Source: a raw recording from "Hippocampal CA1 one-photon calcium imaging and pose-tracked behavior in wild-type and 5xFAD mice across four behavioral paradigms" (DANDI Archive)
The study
A dataset of one-photon miniscope calcium imaging in hippocampal CA1 of freely moving wild-type and 5xFAD (Alzheimer's model) mice, in open fields and a contextual fear task, some with saline or the NMDA-receptor blocker MK-801. It was collected to ask how CA1 cells represent place, movement, objects and context across days, genotypes and treatments.

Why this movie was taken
It is one of many sessions, not chosen for what it shows. A 12-month-old male 5xFAD mouse is back in a chamber first explored two weeks earlier; 7 days earlier it got a footshock there, then MK-801 (0.3 mg/kg). No shock or injection today. GCaMP6s brightens as calcium rises in active neurons. Left: fluorescence. Right: local rise above each pixel's 30th percentile, diffuse background removed, black 0 to white +33.7%; field-wide changes show only on the left. The clip is 59.43 s, starting 142 s into a 5-min session; each frame averages 10 raw frames (about 0.34 s), so fast events blur. Pixels 2.5 µm; rigid motion correction, no bleaching correction. The animal is not shown; scored freezing: 8.7-9.7, 11.3-12.8, 15.2-17.4, 23.0-24.1, 36.7-38.0, 42.8-44.0 s.

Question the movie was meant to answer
Which CA1 cells are active, and when, during re-exposure to the chamber, and does activity relate to movement or freezing?

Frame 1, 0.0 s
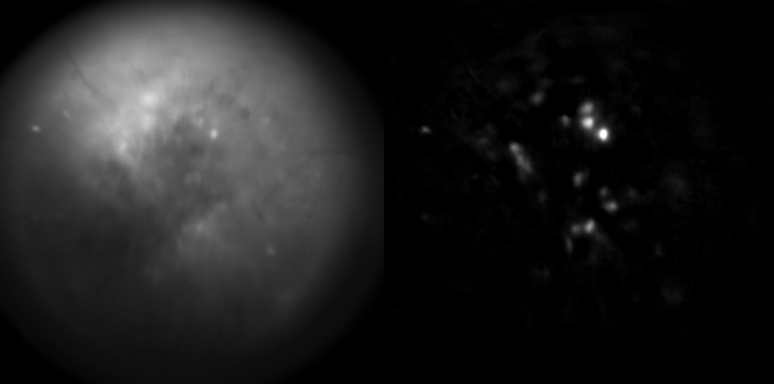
CA1 pyramidal cells pack into a thin layer, with inhibitory interneurons limiting how many fire together. In other work, CA1 pyramidal cells typically fire in bursts when the animal occupies particular places, and overlapping sets of them are thought to represent a context. Spikes open voltage-gated calcium channels, and GCaMP6s reports the calcium that enters, but it outlasts the spikes by a second or more, so a bright soma means recent firing rather than firing at that instant. The session asks which cells are recruited when this 5xFAD mouse returns to the chamber where it was shocked, and whether their activity follows movement or freezing.

At this moment the population is sparsely active. About a dozen compact, soma-sized spots stand above their own baselines; the strongest is in a tight group of three, with weaker cells scattered below it. An elongated signal to one side could be several overlapping cells or a process. The broad glow in raw fluorescence probably mixes out-of-focus cells and neuropil with uneven expression and illumination, so it does not measure activity. Dark areas may hold silent, unlabelled or out-of-focus neurons. No freezing is scored yet, but one frame cannot link these cells to behaviour, amyloid pathology or the earlier MK-801.

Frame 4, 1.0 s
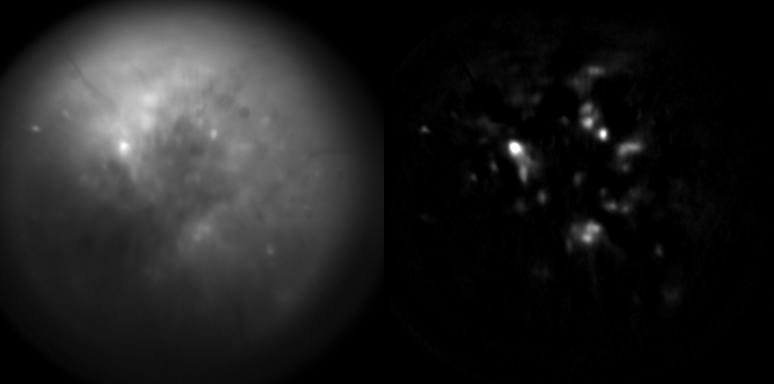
The active set is turning over: new CA1 cells are joining while those active earlier fade. The clearest recruit lies at one end of the elongated signal, where a compact soma jumps from moderate to the brightest in the field between 0.7 and 1.0 s and also stands out in raw fluorescence. So steep a rise probably reflects a burst of spikes, with calcium entering faster than pumps and buffers can clear it. A separate narrow body below it began brightening earlier, which favours overlapping cells over a single process, though a dendrite remains possible.

From about 0.7 s, more cells also light up in the lower cluster, and an elongated patch appears beside the group of three. That group dims only slowly, as expected if firing has eased while calcium and GCaMP6s recover. These near-coincident rises could reflect shared input or position, but one instance cannot show an assembly. No freezing is scored, so freezing does not explain this recruitment.

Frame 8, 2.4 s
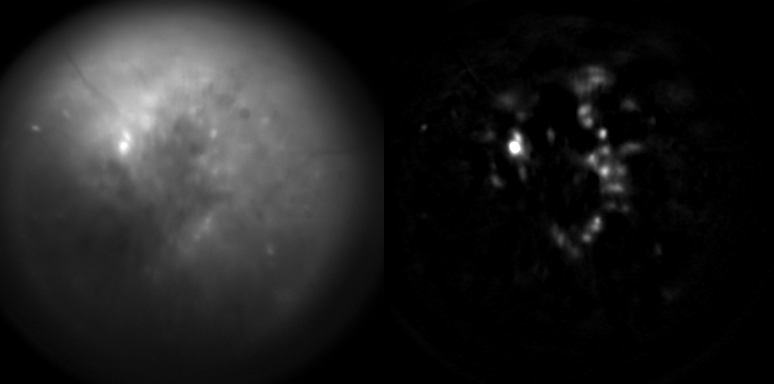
A local set of CA1 cells is now recruited almost together, while the previously active set keeps decaying. Between the group of three and the lower cluster, several soma-sized spots begin to rise at about 2.0 s and are clearly active by 2.4 s. Their close timing suggests shared excitatory input, perhaps from CA3, or a brief release from inhibition. Because the signal is so crowded, scattered light or neuropil may link some of these spots. Fainter cells also appear beside the lower cluster, whose earlier members fade, and a diffuse patch above the group of three strengthens from 1.7 s, probably from out-of-focus cells or neuropil.

The brightest soma stays high, consistent with further spiking or slow GCaMP6s decay, and a neighbour touching it lights up from 1.7 s. The narrow body below fades meanwhile, which further favours separate cells. No freezing is scored, so this recruitment belongs to a non-freezing period, but movement itself is not shown.

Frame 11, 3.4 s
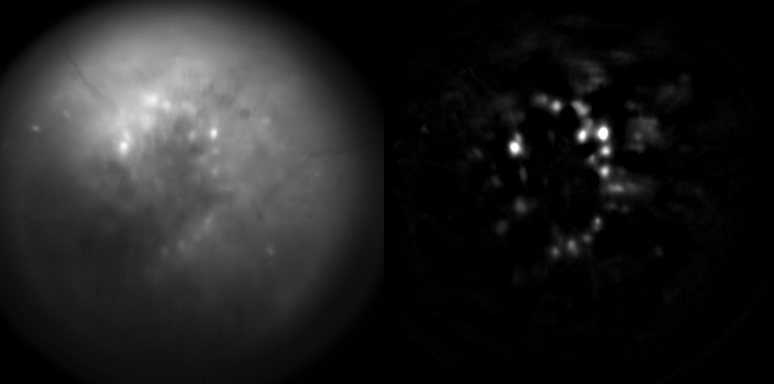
A second, wider wave of CA1 recruitment begins between 2.7 and 3.0 s. One member of the group of three rises steeply to rival the brightest soma, and a neighbour beside it goes from near baseline to bright by 3.4 s. Because this member had only been dimming, the new rise means it fired again, probably in a burst. More cells join on the far side of the group, and others in the lower cluster; the strongest recruits also stand out in raw fluorescence.

The string of cells below the group is splitting: two somata keep high calcium, while others fade, so cells that rose together need not keep firing together. The first bright soma and its touching neighbour are slowly dimming.

Near-simultaneous onsets in separate places suggest shared drive or a brief population event, though a small focus shift could contribute to the changes in diffuse patches. Freezing is still not scored, so this wave too occurs outside it.

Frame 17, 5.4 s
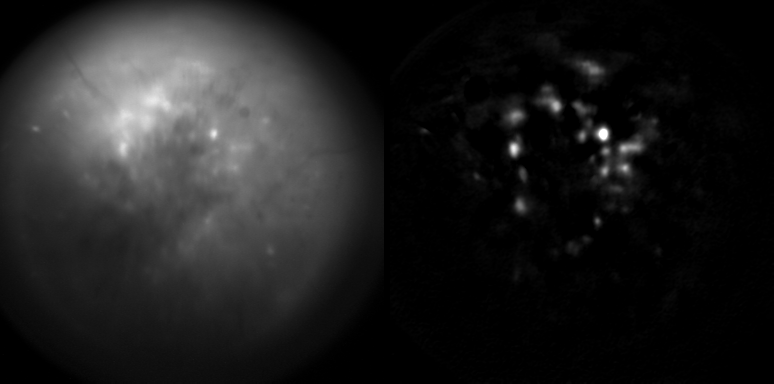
The second wave of CA1 activity is winding down while a new local set of cells takes over. From 3.4 to about 4.7 s most members fade gradually: the partner beside the brightest cell, the string below it and the lower cluster. This gradual fall fits firing that has eased while calcium is cleared and GCaMP6s recovers. The brightest cell follows the same course: its raw fluorescence peaks near 4.0 s and has lost about a fifth of its rise by 5.4 s. Its local signal sits at display maximum and hides that decline, so its steady look is not evidence of continued spiking.

Between 4.7 and 5.4 s, a patch of several cells just outside the string rises quickly and becomes visible in raw fluorescence too. Older string members keep fading next to it, so neighbours are being recruited at different times. A blurrier patch above the first bright soma also builds from about 4.4 s, probably from out-of-focus cells or neuropil. Diffuse texture changes around 5 s, so a small tissue or focus shift may contribute to both. This turnover again precedes any scored freezing.

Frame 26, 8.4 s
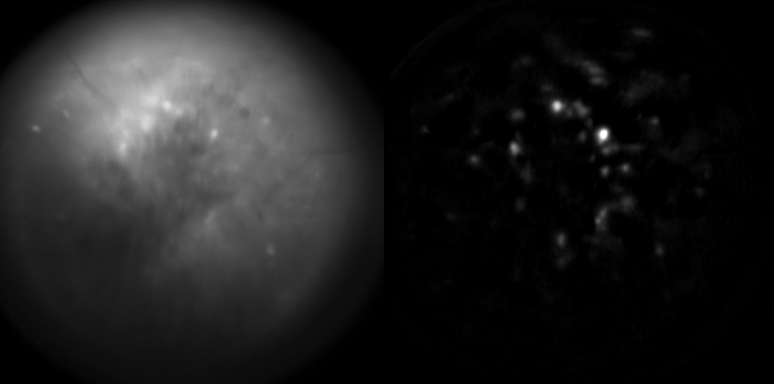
Activity in CA1 is passing from the wide wave to a few newly recruited cells. The patch beside the string fades, as do the first bright soma and the blurry signal above it, consistent with eased firing and slow calcium clearance. Meanwhile a moderately active soma between that blurry signal and the group of three climbs from about 6.4 s, peaks near 7.4 s and stands out in raw fluorescence before dimming, which suggests a fresh burst. The brightest cell looks constant only because it is at display maximum. In raw fluorescence it has lost about half its rise by 8.4 s, interrupted by a small rebound near 6.7 s, so a few renewed spikes on a decaying signal fit better than sustained firing.

By 6.7 s a thin streak joins the area just below the brightest cell, then fades. It could be a dendrite, but overlapping cells in the fading patch could look the same.

At 8.1-8.4 s a curved string of signal and a small lower pair appear where little was active before. These onsets fall just before freezing is scored at 8.7 s. One coincidence cannot tie them to freezing; place or changing movement could also recruit them.

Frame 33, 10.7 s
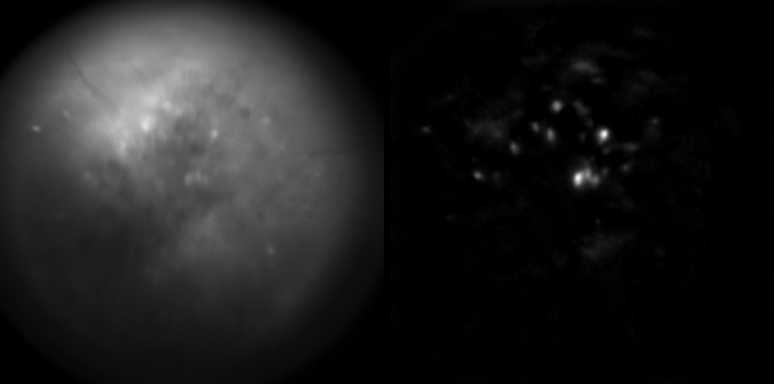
CA1 recruitment continues through the scored freezing bout (8.7-9.7 s) and then shifts to another local set. The curved string and lower pair dim from 8.7 s and are nearly gone by 10.1 s, so their firing had probably eased by about freezing onset, with calcium then clearing. During the bout, a soma just below the one that peaked near 7.4 s, on the inner side of the ring of active cells, rises by 9.1 s, peaks near 9.4 s and fades. The brief blur below it could be its dendrite or an out-of-focus neighbour. A smaller cell joins beside it at 9.4 s.

After freezing ends, a pair appears farther out by 10.1 s. A tight cluster below the brightest cell then rises steeply: one side leads at 10.4 s, and adjoining bodies follow by 10.7 s, also visible in raw fluorescence. Staggered bursts under shared input could explain this, though scattered light may blend neighbours. Broad hazy patches strengthening elsewhere probably come from neuropil or out-of-focus cells.

The brightest cell goes on dimming smoothly in raw fluorescence before, during and after the bout, with no step at either edge, so it shows no obvious link to freezing.

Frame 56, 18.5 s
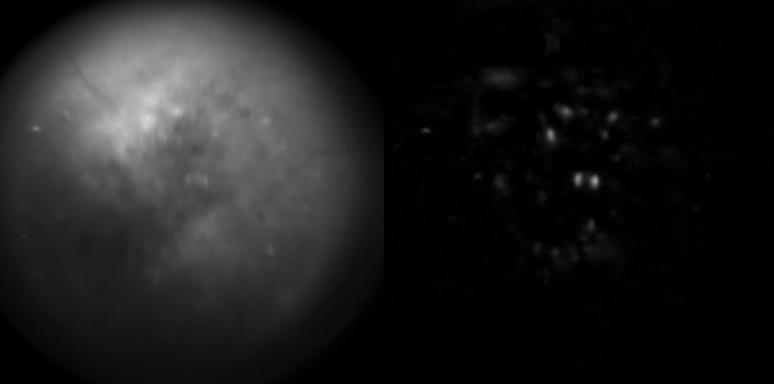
CA1 now re-recruits cells that fired earlier, but in a different order. The tight cluster below the long-bright cell fades by 13.4 s, after a third cell beside it has briefly lit near 12.1 s. One of its follower bodies then returns by 14.1 s, peaks around 15.8 s and stands out in raw fluorescence, while the earlier leader stays dim and jumps only between 16.5 and 16.8 s. This reversal argues against a fixed firing sequence; shared input with variable spiking in each cell fits better.

The long-bright cell continues to decline, consistent with eased firing. A haloed soma beside it is bright at 12.1 s, during freezing, and then fades; its halo is probably scattered light or neuropil. A separate row of cells far below is active by 14.1 s, but is partly replaced by neighbours by 17.1 s.

The returning body and the row both begin about 1 s before freezing onset at 15.2 s, whereas the former leader bursts within the bout. The pair is dimming at 18.5 s, after it ends, but one upper cell has brightened again. Freezing therefore neither silences CA1 nor recruits one consistent set here.

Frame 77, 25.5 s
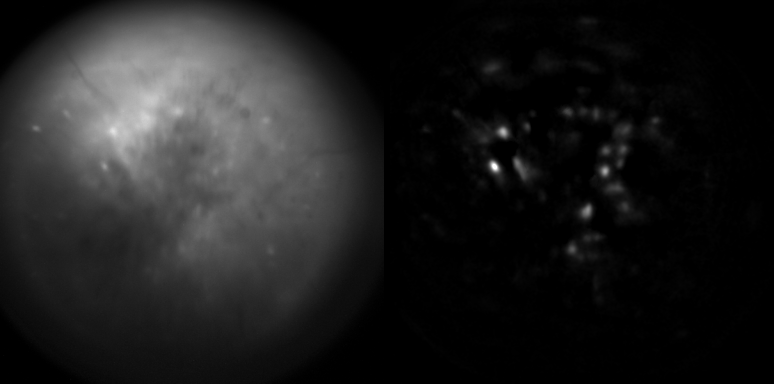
CA1 shifts from a few active cells to a wide recruitment, then to a strong local burst. At 18.8 s, over a second after freezing, a soma on the outer flank jumps from weak to bright and is down by half within 2 s, as a short burst would be; the pair fades over several seconds meanwhile. By 22.2 s a row of four somata above it, a string of cells on one flank and two cells on the other are active together. Shared excitatory drive could explain this, although a small focus shift might add to it, since the cells ring a dark area. Their later courses differ, which argues against focus alone: the row and string dim slowly while activity on the second flank spreads to a lower soma by 23.2 s and involves several neighbours by 24.2 s.

That spread overlaps freezing (23.0-24.1 s), but the first cells on that flank were active beforehand. Two somata on the opposite flank then burst one after the other, the lower from 24.5 s and the upper at 25.5 s, when both are very bright and stand out in raw fluorescence; the adjacent streak may be a dendrite or out-of-focus cells. The soma below the former pair also re-brightens after fading, so it probably fired again. Recruitment again occurs before, during and after freezing.

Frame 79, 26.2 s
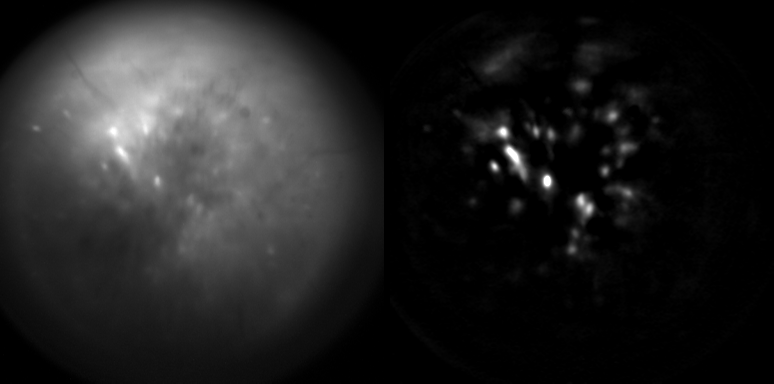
CA1 enters a fast, wide recruitment that grows from the two somata that had just burst. The upper one brightens further by 25.9 s while the lower dims by 26.2 s, so they probably share only part of their input. Nearer the centre, a soma barely visible at 25.9 s is among the brightest in the field at 26.2 s and stands out in raw fluorescence, as expected from a strong burst. Other cells join around the dark area, including a neighbour beside the soma below the former pair, while the row of four largely fades.

The streak extends toward the upper soma, then its near end becomes very bright with a weaker tail. That could be a soma with its dendrite, but overlapping cells firing in turn fit as well.

Near-simultaneous sharp onsets suggest shared excitation or brief disinhibition. Focus shift may add to the strengthening hazes, but hardly explains such selective jumps. The wave begins about 2 s after freezing ended, with none scored now. The recorded body-motion index has risen nearly threefold over the previous 2 s period, so the wave comes as the animal becomes more active; place or speed input could drive it, but one coincidence does not show that.

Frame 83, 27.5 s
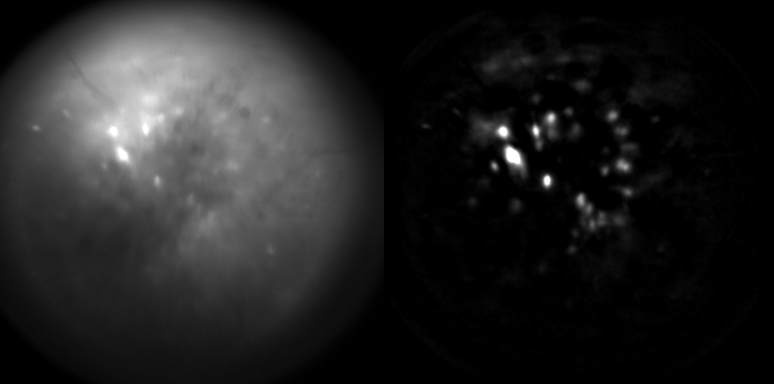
The wide CA1 recruitment stops growing as a whole and passes to new neighbours while its first members decline. The near end of the streak keeps brightening and broadens into a soma-sized body, also brighter in raw fluorescence, while its tail stays weak. A strongly bursting soma fits best, perhaps joined by an overlapping cell; scattered light and display saturation exaggerate its width.

Between that soma and the dark area, a cell jumps by 26.5 s, and a thin line running outward from it strengthens at the same time, then fades by 27.2 s. This could be calcium in its dendrite. An adjacent soma rises only from 26.9 s and stays bright. On the far flank, a pair strengthens more gradually.

The two touching cells below the dark area fade, and small neighbours appear beside them by 27.5 s. Changing haze then hints at a focus shift, so those last onsets are less certain. No freezing is scored.

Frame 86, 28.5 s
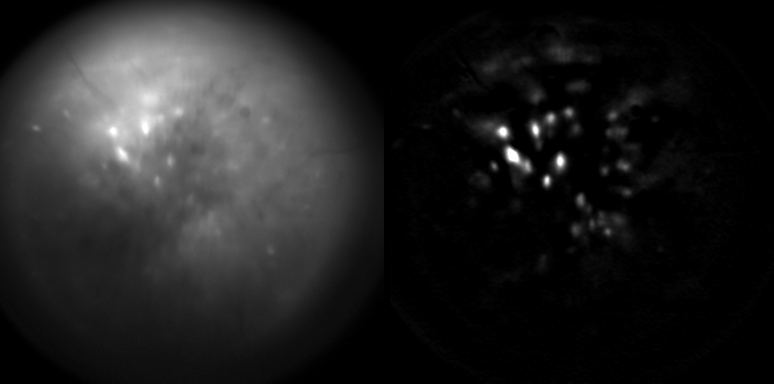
CA1 keeps adding single cells at sharp, separate times while the far flank of the wide recruitment subsides. Beside the bright soma between the streak and the dark area, a neighbour goes from baseline to very bright between 27.5 and 27.9 s, strengthens by 28.2 s and appears in raw fluorescence. A burst fits this steep onset, and because the older soma is slowly dimming meanwhile, adjacent cells are clearly firing at different times.

The streak's bright body stays at display maximum but weakens in raw fluorescence, so saturation hides its decline. By 28.5 s a compact body stands out along its flank, distinct from the weak tail, so overlapping cells now explain at least part of the streak better than one soma with a dendrite.

Two cells bordering the dark area also brighten at 28.5 s. One of them is centred about 15 µm from the cell that jumped at 26.5 s and overlaps it, so two neighbours probably fire in turn at that site. Cells on the far flank fade. Below, the small neighbours strengthen by 28.2 s, making brief focus change a less likely explanation. No freezing is scored, and the recorded body-motion index remains moderately high, so this recruitment belongs to a period of movement.

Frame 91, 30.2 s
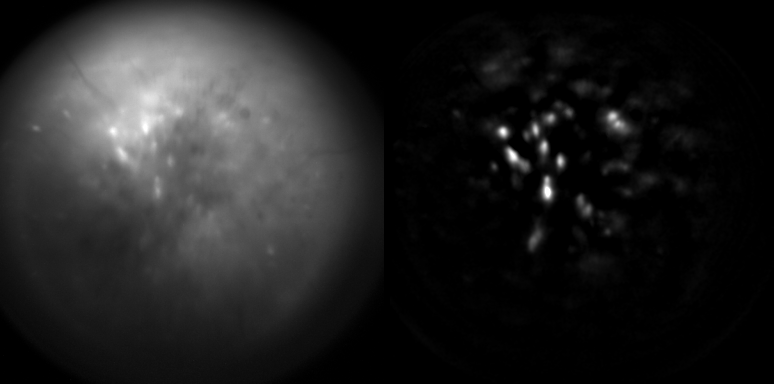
CA1 pauses for most of a second, with existing signals mainly decaying, then recruits a new set of cells. At 29.5 s a body touching the lower of the bright central somata begins to rise. By 29.9 s it is at display maximum and visible in raw fluorescence, while the older soma dims. This steep rise fits a burst in an adjacent cell, although a dendrite of the older one is not fully excluded.

By 29.9 s another soma lights up above this pair, and a tight pair on the far flank begins brightening, also in raw fluorescence by 30.2 s. An elongated body well below follows. Such closely timed onsets at separate sites could reflect shared excitation or brief disinhibition. Haze on the far flank also changes shape, so a tissue or focus shift may contribute there.

The streak's smaller body strengthens through 29.5 s as the main one declines, further supporting overlapping cells. The small neighbours below the dark area mostly fade. No freezing is scored.

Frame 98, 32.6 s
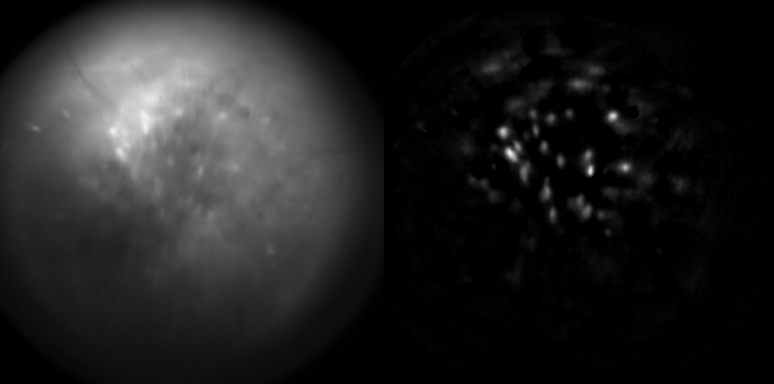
CA1 activity moves across the dark area as the set recruited around 30 s declines. The burst body touching the lower central soma stays near display maximum until 30.9 s, then fades. The lower member of the far-flank pair and the elongated body below also fade, while the pair's upper member dims more slowly, so its firing probably lasted longer.

On the opposite side of the dark area, a faint soma is already rising at 30.9 s. By 31.6 s it is brighter, and a neighbour touching it has jumped from baseline to display maximum; both appear in raw fluorescence. A burst in the neighbour fits this, though the two could be one soma and its dendrite. Another body also appears below the fading burst cell by 31.6 s, and a soma farther out strengthens by 31.9 s. Shared input with different spike timing could explain these staggered onsets.

A small body emerges beside the streak by 32.2 s, again favouring overlapping cells there. No freezing is scored.

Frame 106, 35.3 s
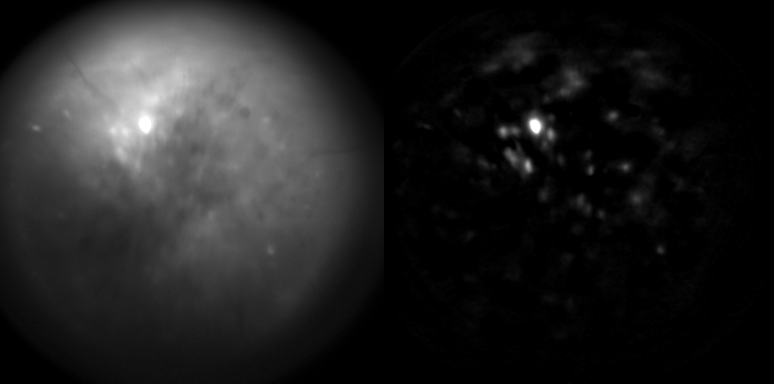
CA1 passes from a wide, fading set to one exceptionally strong burst. From 32.9 to 34.2 s, cells on both sides of the dark area mostly dim together, so their firing has probably eased while calcium clears. A soma on the dark area's border, between the streak and the central cells, then fires again. Its centre matches the border cell that brightened at 28.5 s, and lies roughly 12-15 µm from the overlapping neighbour that jumped at 26.5 s. From a weak residual signal it rises at 34.2 s, reaches display maximum by 34.9 s and also dominates raw fluorescence. Such a large, fast rise fits a prolonged burst; in other work, dendritic plateau potentials drive complex bursts in CA1 pyramidal cells [PMC6478939], but that is only a guess here. Scattered light probably exaggerates the soma's width at 35.3 s.

A neighbour beside it brightens more modestly from 34.2 s, so any shared input produced very unequal responses. Along the streak, a compact lower body stands out by 34.9 s as the upper part fades, again favouring separate cells. Haze beyond the burst may be neuropil or out-of-focus cells. The burst precedes the next scored freezing by about 2 s and falls where the recorded body-motion index is highest in the clip, so it goes with vigorous movement if with anything.

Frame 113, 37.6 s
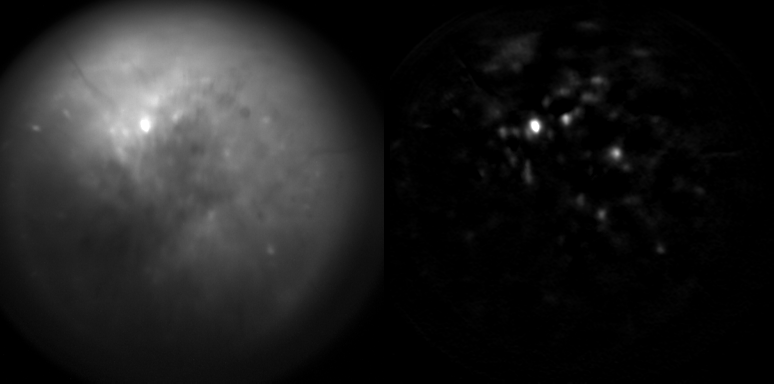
CA1 recruits two new sites around freezing onset, while the exceptional burst winds down only slowly. The burst soma remains at display maximum, but its saturated core and raw signal shrink from 35.6 s. This fits slow calcium clearance after intense firing, perhaps with some continued spiking. Well below it, a soma and its dimmer neighbour rise at 35.6 s, peak near 36 s and fade, so their activity began before freezing.

Between 36.3 and 36.9 s, a soma across from the burst cell and a haloed soma on the far flank both brighten sharply, suggesting bursts. The onsets straddle the start of freezing (36.7 s), so their order is unresolved. Over the same interval, the haze above the burst cell gives way to a string of small spots around a dark oval, and the streak's compact body becomes elongated. A tissue or focus shift, perhaps from a change in movement, could contribute, which weakens any link between this recruitment and freezing.

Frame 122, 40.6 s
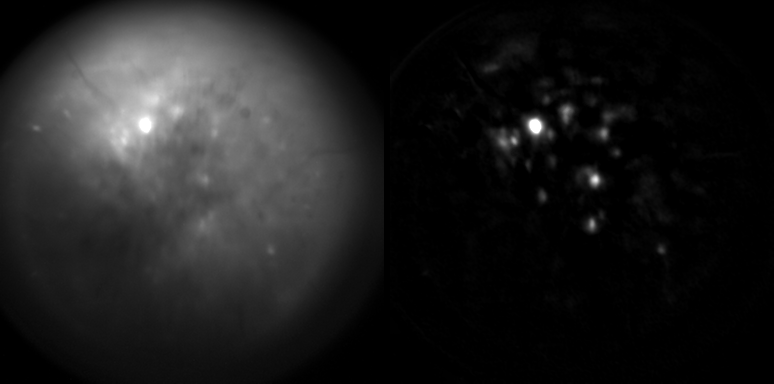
CA1 activity rebuilds after the freezing bout ends at 38.0 s, starting with the exceptional burst cell. This soma stays at display maximum, but its saturated core and raw signal expand from 38.3-38.6 s and keep growing until about 40.3 s, to slightly more than in the first burst. Slow decay alone would not do this, so it fired a second strong burst. The haloed soma on the far flank, recruited around freezing onset, simply fades.

By 39.6 s two separate somata below the dark area strengthen. One had been faintly active and soon dims again; the other lies beside a fading cell and stays bright, another case of adjacent cells active at different times. By 40.0 s a small soma near the burst cell brightens and an elongated body appears on its other side, perhaps overlapping cells. Between 40.3 and 40.6 s a barely visible soma within the dark area jumps to very bright, also in raw fluorescence, as expected from a burst. It is the same cell that peaked at 15.8 s as part of the tight pair. The long-bright cell of the first 10 s also begins to fire again at 40.6 s, so cells silent for 15-20 s are being reused.

These staggered onsets argue for varied inputs rather than one synchronous event or focus shift. They follow freezing, and the recorded body-motion index is about twice its value during the 2 s period around the bout, so some movement has resumed.

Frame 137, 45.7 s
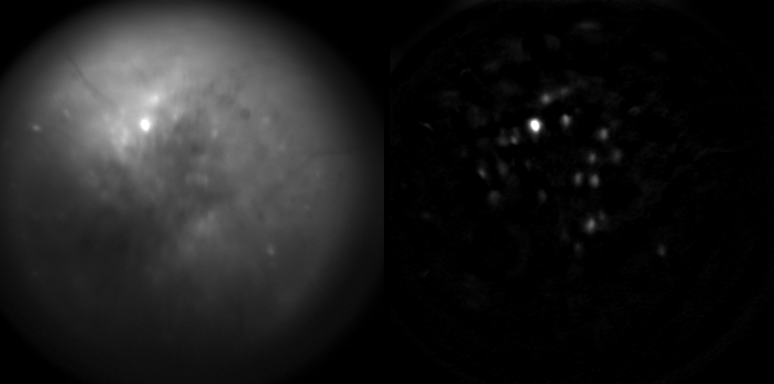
CA1 recruits neighbours one after another around a freezing bout (42.8-44.0 s), then activity subsides. The soma in the dark area that burst at 40.6 s fades gradually, while the long-bright cell of the first 10 s, on the far flank, peaks near 41.3 s. A cell on the opposite side of the dark-area soma's dim companion appears by 42.0 s, where one last lit at 12.1 s. The companion is the cell that led this cluster at 10.4 s; after a weak rise at 41.0 s it jumps between 42.6 and 43.0 s to exceed the fading dark-area soma, also in raw fluorescence. Its delayed rise suggests a separate burst rather than scattered light, but the sampling straddles freezing onset.

Within the bout, a soma well below re-brightens at 43.3 s and one just above the pair lights up by 43.7 s, so firing resumed or began there during freezing. After freezing, a compact soma near the exceptional burst cell brightens by 45.0 s, where an elongated signal had faded.

The exceptional burst cell slowly loses raw signal from about 42 s and its saturated core shrinks, without following the bout. Recruitment again spans freezing boundaries, giving no clear freezing-specific set.

